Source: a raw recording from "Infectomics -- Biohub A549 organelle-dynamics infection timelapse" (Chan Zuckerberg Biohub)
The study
The archive films live A549 human lung adenocarcinoma cells carrying fluorescent reporters, uninfected or infected with Zika or dengue virus, on a combined label-free and light-sheet microscope. With this marker there are 45 dengue fields (five wells) and 9 uninfected fields (one well).

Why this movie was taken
It is one of many fields collected to follow cells during infection, not chosen for what it shows, and may be uneventful. Dengue virus was used at MOI 5. Left panel: fluorescence; green is G3BP1, a cytosolic protein that gathers in stress granules; magenta is pAL40, a viral infection reporter. The record does not explain how pAL40 works; from general knowledge, such sensors are anchored in the endoplasmic reticulum and move into the nucleus when cut by the viral protease. Right panel: label-free phase, same field, one plane. 67 frames, 30 min apart, 5 to 38 h after infection (taking the archive's 'hours post perturbation' as the first frame); 0.227 µm per pixel. Fluorescence is a projection that may not span the cells' depth, with gamma 0.7; the brightest parts can saturate. Bleaching, drift and focus are uncorrected. Fields of one well may overlap.

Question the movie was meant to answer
Do the distributions of G3BP1 and the infection reporter, and the cells' shape and survival, change over this period, and if so when and in which cells?

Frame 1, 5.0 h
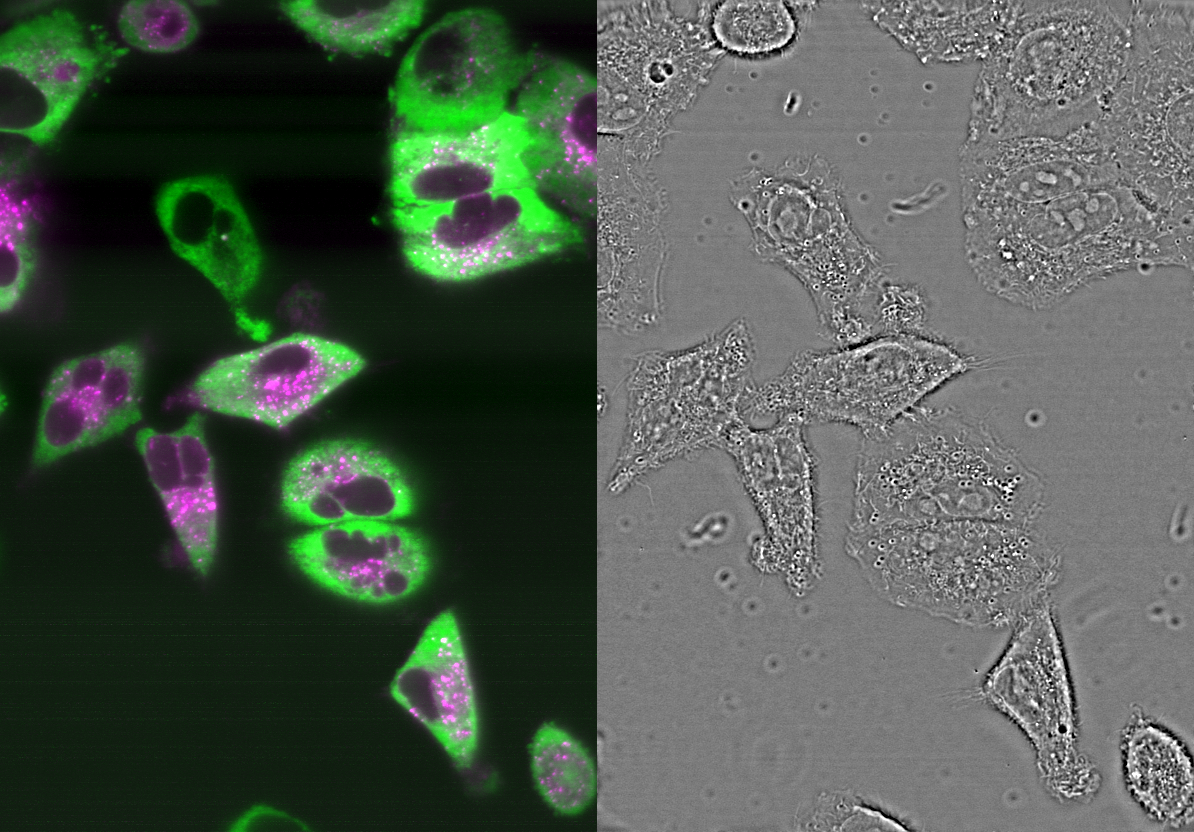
These A549 lung epithelial cells are early in exposure to dengue virus. The virus enters by endocytosis, then translates and copies its RNA on ER membranes, where its NS2B-NS3 protease cuts the viral polyprotein. If pAL40 works like similar sensors, that protease would free it from the ER to enter the nucleus. G3BP1 reads a host response: when stress stalls translation, it condenses with untranslated mRNA into stress granules. In other studies dengue often suppresses these granules, so G3BP1 could stay diffuse even in infected cells.

At 5 h there is no clear stress response. G3BP1 fills the cytoplasm smoothly and is excluded from the nuclei, though its level differs greatly between cells. pAL40 sits mainly in clustered puncta beside the nuclei, probably in ER-derived or endolysosomal compartments, and outlines the nuclei of one wedge-shaped cell, as an ER-anchored protein would. The weak nuclear haze there may be baseline or out-of-focus signal, so it does not establish infection. One elongated cell has almost no pAL40 and could hardly report infection.

Most cells are spread and attached, with vesicles or lipid droplets in the adjoining pair; a few are compact. Several contain lobed or multiple nuclei, probably a pre-existing trait of this line rather than a viral effect so early.

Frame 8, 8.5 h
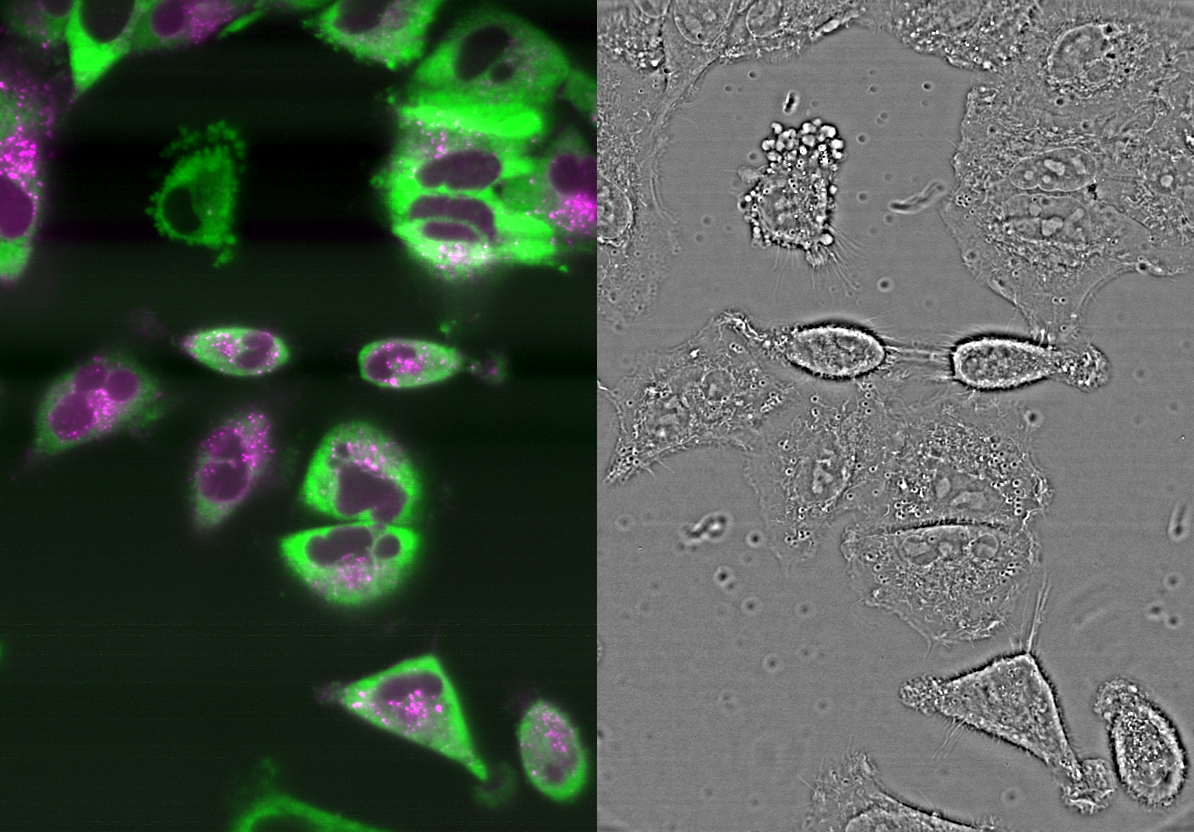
One cell is still able to complete mitosis, and its daughters get away intact. The spindle-shaped cell rounds up by 7.5 h, is cleaved in two at 8.0 h, and half an hour later the daughters have elongated and pulled apart, still joined by thin strands (retraction fibres or a midbody bridge). Each inherits pAL40 puncta and has already rebuilt a nucleus that excludes G3BP1. The faint pAL40 within those nuclei may be reporter trapped as the envelope re-formed, so it is not evidence of protease activity.

The elongated cell almost lacking pAL40 abruptly retracts and blebs between 8.0 and 8.5 h. Its cortex is probably contracting hard, as in early apoptosis, but blebbing can be reversible, and the cell keeps G3BP1 in its cytoplasm and out of its nucleus. Viral damage cannot be inferred.

Elsewhere, the wedge-shaped cell flattens and cells move about. G3BP1 forms no clear stress granules, and the nuclear pAL40 haze shows no convincing rise, favouring baseline.

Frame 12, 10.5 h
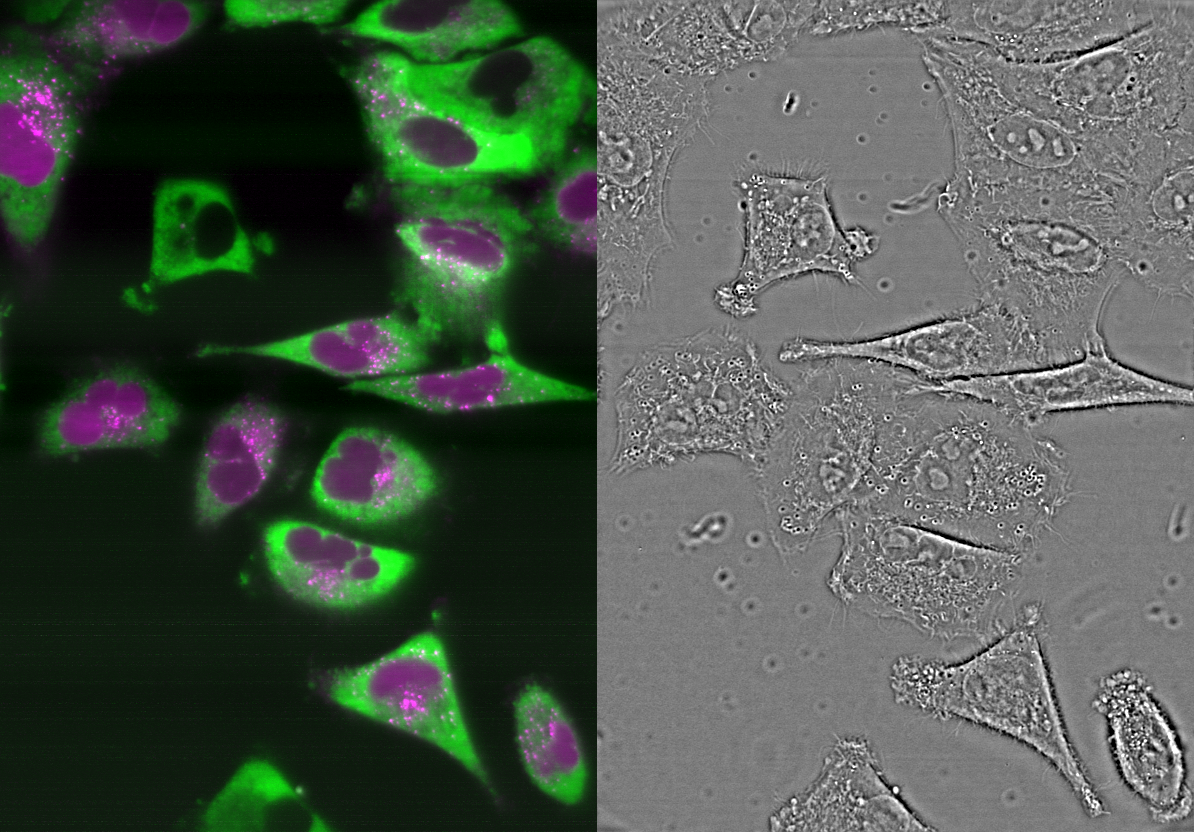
Nuclear pAL40 is now rising in many cells, the first change that fits viral protease activity. The multilobed cell at the left leads, its diffuse nuclear signal about doubling between 7.5 and 10.5 h; the adjoining pair has climbed by about half since 8.5 h, and the left-edge cell, the wedge-shaped cell and the daughters also gain signal, while perinuclear puncta persist. If pAL40 is cut from the ER, this is an early freed fraction; a similar ER-anchored dengue reporter began entering nuclei about 8 h after infection [PMC9640912]. The reporter-poor nucleus stays dark, and nuclei in uninfected fields of this experiment show no comparable rise, which argues against leakage or a focus shift. The upper right-hand cells have barely changed, so cells start at different times.

The reporter-poor cell survives: its blebs largely subside and it respreads by 10.5 h with G3BP1 still excluded from its nucleus. My earlier lean toward early apoptosis was wrong; its cortex probably contracted transiently.

The daughters re-adhere and stretch out long processes, and a cell above them spreads toward them, its G3BP1 dimming probably as it thins. G3BP1 stays diffuse, without clear stress granules.

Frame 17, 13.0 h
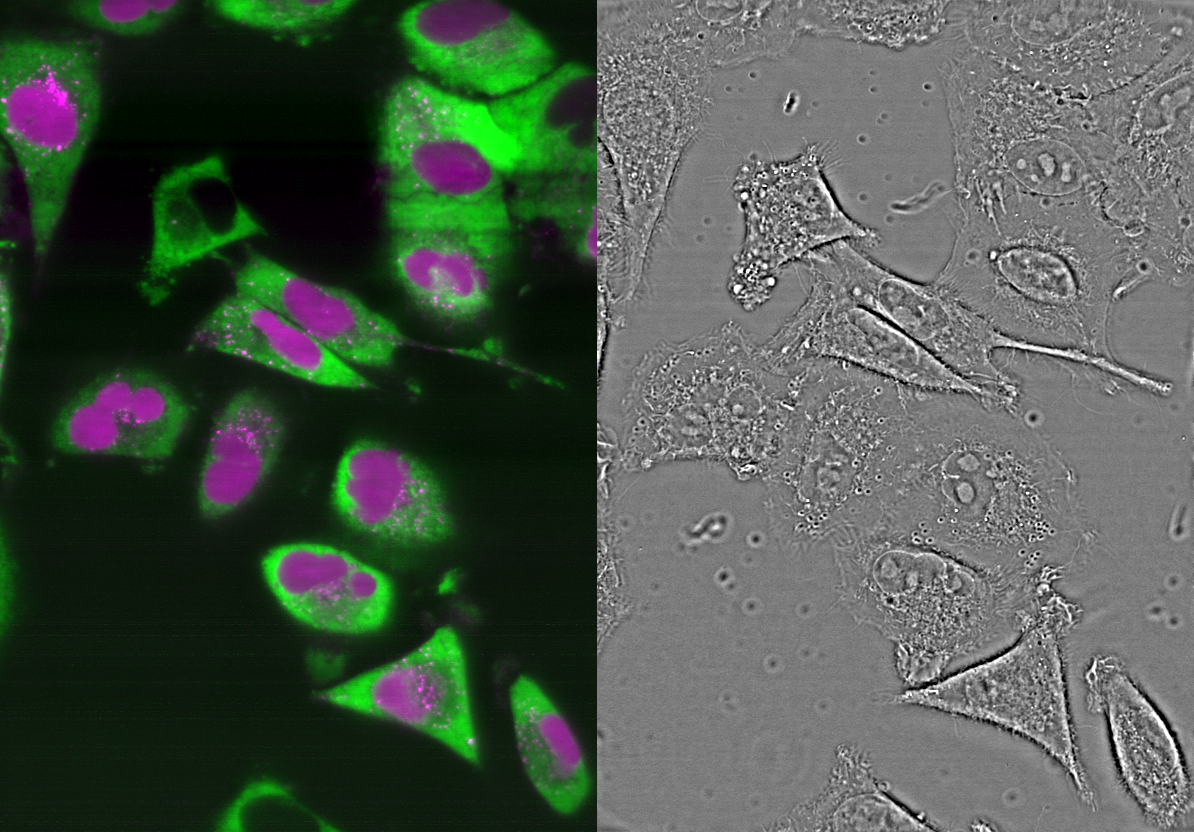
Freed pAL40 keeps building up in the nuclei. By 13.0 h diffuse nuclear signal is roughly three times its 5 h level in the multilobed cell and the adjoining pair, it climbs steadily in the daughters and the left-edge cell, and more modestly in the wedge-shaped cell, while perinuclear puncta thin out in several of them. That shift fits ongoing cleavage by viral protease as dengue translation expands. Nuclei in uninfected fields of the same experiment do not fill over these hours, so the rise goes with infection rather than with time, imaging or reporter expression alone, although cleavage itself is not shown. The dark nuclei of the reporter-poor cell and a bright-G3BP1 cell at upper right are uninformative, because both carry little pAL40.

The reporter-poor cell blebs hard again at 11.5 h, then respreads, so its cortex contracts in repeated, survivable bouts. The daughters shorten, turn and migrate side by side toward it, one trailing a thin tail, so their motility is intact. G3BP1 stays diffuse and cytoplasmic: no clear stress granules accompany the reporter shift.

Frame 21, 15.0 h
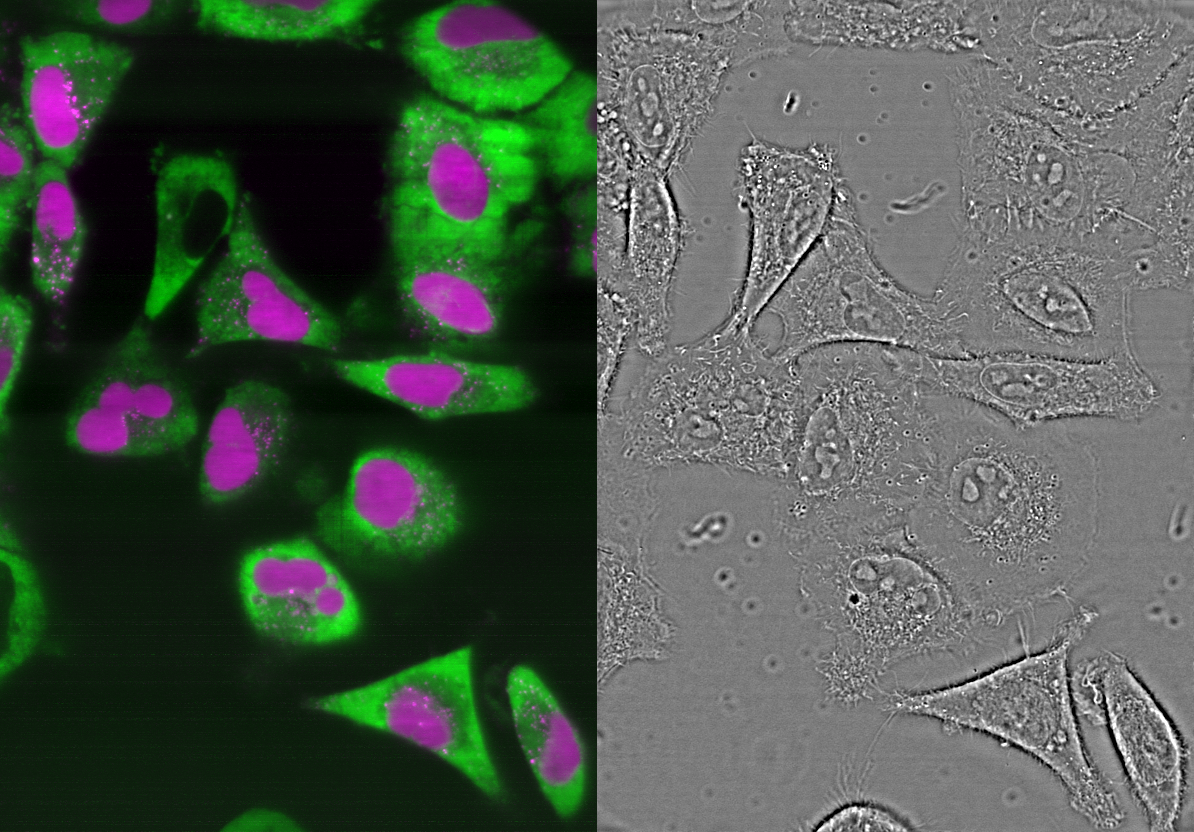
Probable viral protease activity has not blocked division. The left-edge cell, whose nucleus was already rich in pAL40, rounds up with chromosomes aligned on a metaphase plate at 13.5 h. It is two cells by 14.0 h, and both are respreading by 15.0 h. Once the envelope breaks down, its nuclear pAL40 disperses through the cell, leaving puncta, then is concentrated in both daughter nuclei within half an hour. That fits a soluble reporter fraction that is actively imported, as expected for freed pAL40, though it does not show what freed it.

Nuclear pAL40 also keeps rising in non-dividing cells, including the right-hand cluster and the multilobed cells, so mitotic mixing cannot explain the trend. The wedge-shaped cell lags, and the reporter-poor nucleus stays dark.

The earlier daughters separate by 14.0 h: one shortens its tail and elongates away, while the other spreads against the reporter-poor cell. A cell at the lower edge rounds at 15.0 h, too cropped to tell mitosis from detachment. G3BP1 still forms no clear stress granules.

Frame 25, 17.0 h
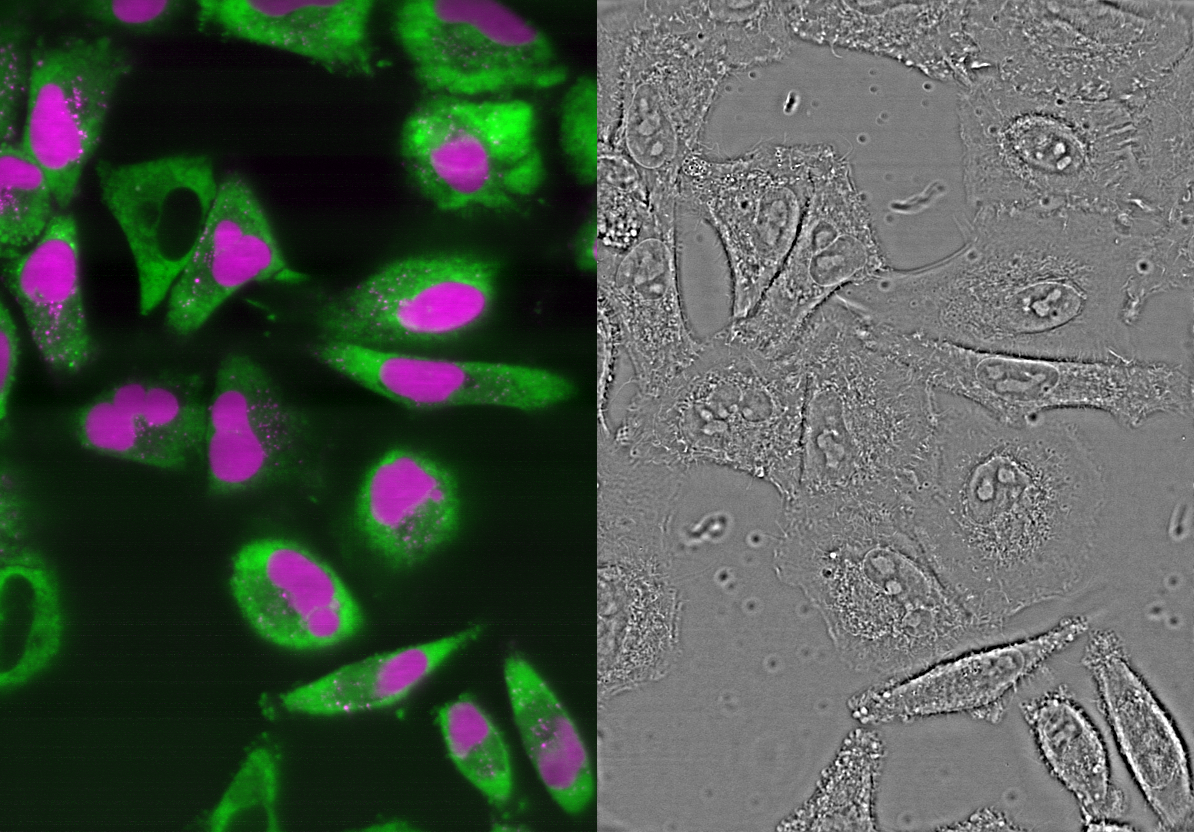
Cells are still completing division while nuclear pAL40 stays high, so the probable infection has not imposed a general mitotic block by 17 h. The triangular cell near the lower right rounds up at 15.5 h, its pAL40 dispersed apart from a few puncta, and is two cells by 16.0 h. Both daughters then elongate and concentrate pAL40 in their nuclei, repeating the soluble, re-imported behaviour seen earlier. The rounded lower-edge cell also probably divided: two blebbing bodies at 15.5 h respread instead of being lost, and the better-seen one carries almost no pAL40.

The lobed-nucleus cell releases its right-hand attachment around 16.5 h, leaving thin G3BP1-bearing remnants, and draws up beside the reporter-poor cell. Its nucleus becomes more compact, probably because the cell narrows. The reporter-poor cell blebs along one edge at 16.0 h, then spreads, its nucleus still dark.

In the right-hand cluster, the lower nucleus gains pAL40 as its cell reshapes. G3BP1 forms no clear stress granules.

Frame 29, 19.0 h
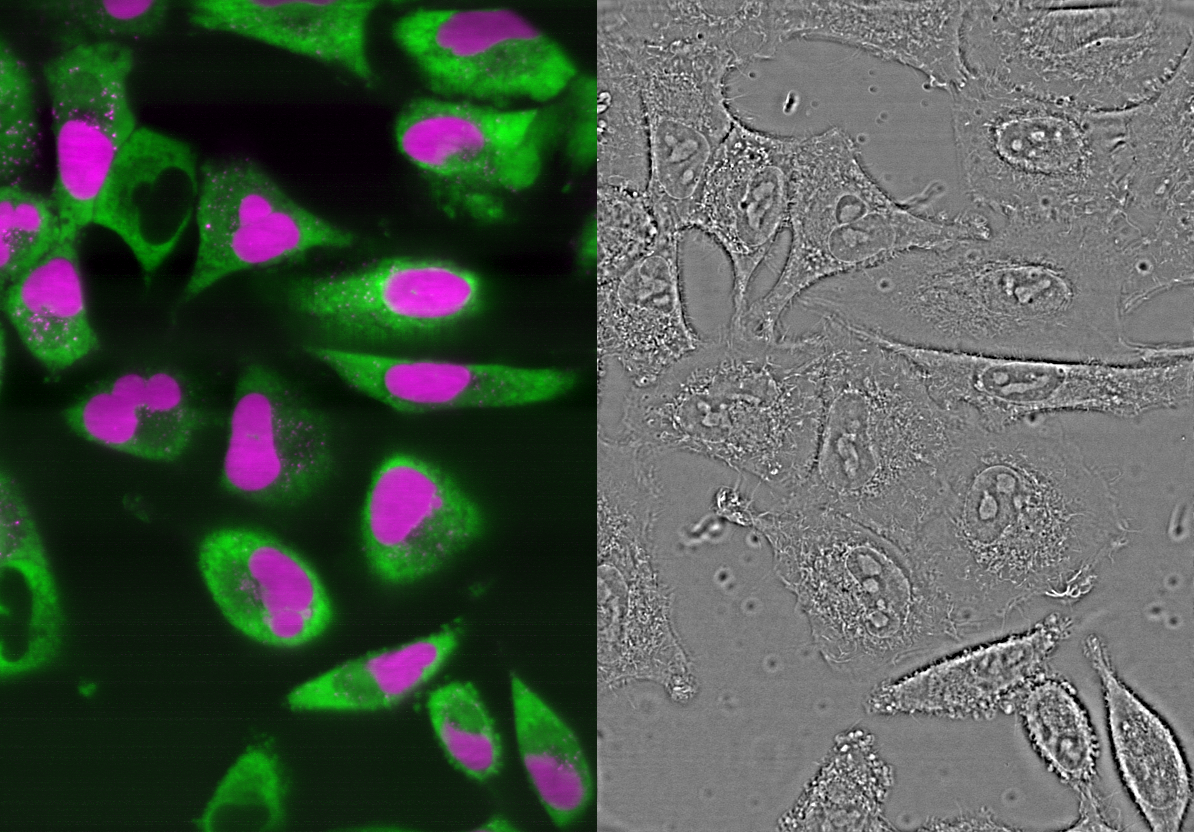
Nuclear pAL40 accumulation is slowing in most cells, now roughly three to five times the 5 h level. It is still gaining 10-20% over these two hours in many nuclei, and the uppermost right-hand cell lags well behind at about half the signal of its neighbours. The nuclei remain below display saturation, so the slowing probably reflects a balance between release, import and loss of reporter, or little ER-bound reporter left to free. The right-hand spindle daughter of the lower-right division also fills, by re-import, further cleavage or both. Perinuclear puncta persist in many cells, so freeing or turnover is incomplete. The reporter-poor nuclei stay dark.

A mostly cropped left-edge cell draws in on retraction fibres at 17.5 h, shows dispersed pAL40 at 18.5 h and has respread with puncta at 19.0 h, probably a mitosis at the border; no death is seen. Motility continues: the reporter-poor cell shifts against its upper-left neighbour while narrowing to a tail, without the earlier blebbing, and the lobed-nucleus cell draws away from it and extends a process to the right.

One cell near the left edge, at 17.0–17.5 h, carries small G3BP1 specks at both ends that are mostly gone by 18.5 h. Their peripheral location makes ruffles or blebs more likely than stress granules. Elsewhere G3BP1 remains diffuse, so the reporter shift still proceeds without an obvious, sustained granule response.

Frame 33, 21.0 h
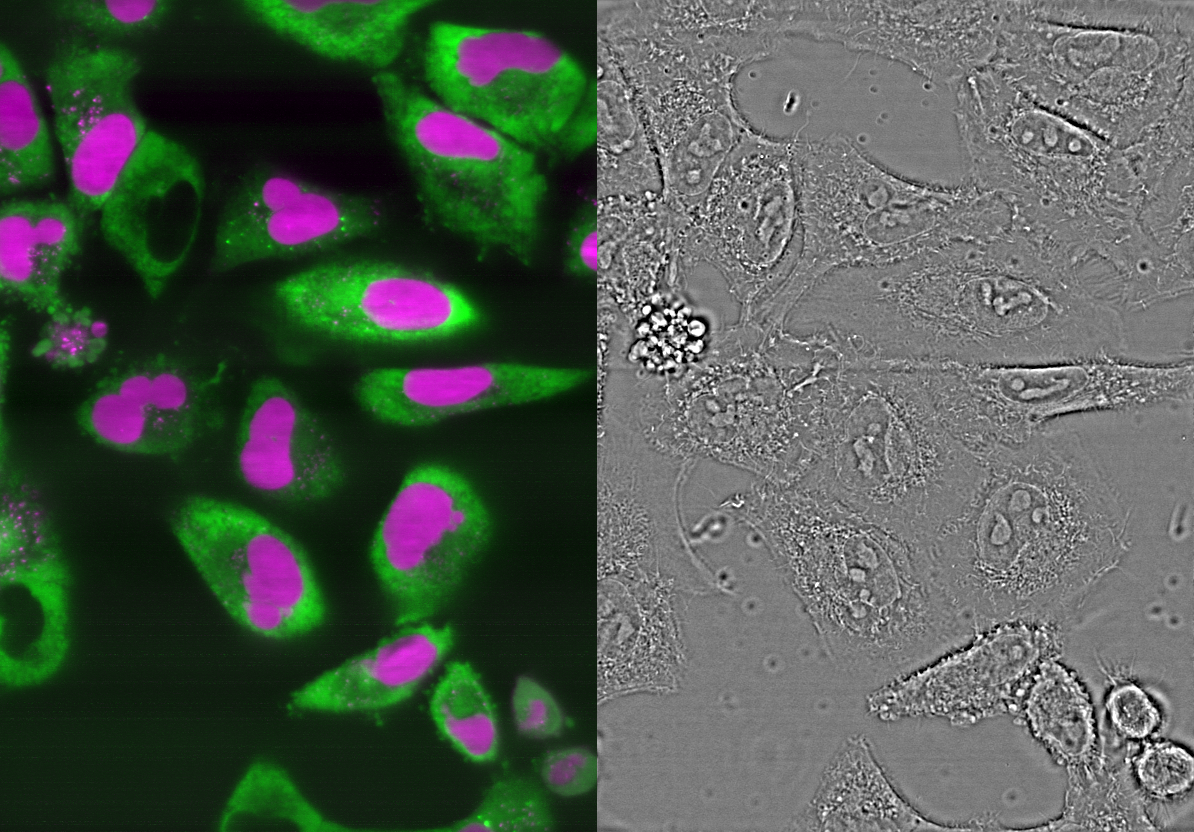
A nucleus-positive cell at the left edge now dies: it is still attached at 20.5 h, but by 21.0 h it has shrunk into a cluster of blebs with pAL40 scattered in fragments. Collapse this complete, unlike the reporter-poor cell's reversible blebbing, probably means apoptosis. Dengue could have triggered it, but one death does not show that.

G3BP1 condenses into the first convincing stress-granule candidates in the lobed-nucleus cell. Discrete cytoplasmic puncta appear at 20.5 h against a dimmer diffuse pool, and fewer remain at 21.0 h. A transient translational stress fits, and this cell already has high nuclear pAL40, so any dengue suppression of granules may be incomplete. A lower-edge cell also shows specks at 20.5 h, but it is cropped.

Meanwhile the spindle cell at the lower right rounds up, disperses pAL40 and divides by 21.0 h, so death and division coexist. The reporter-poor nucleus stays dark; most other nuclei hold their plateau.

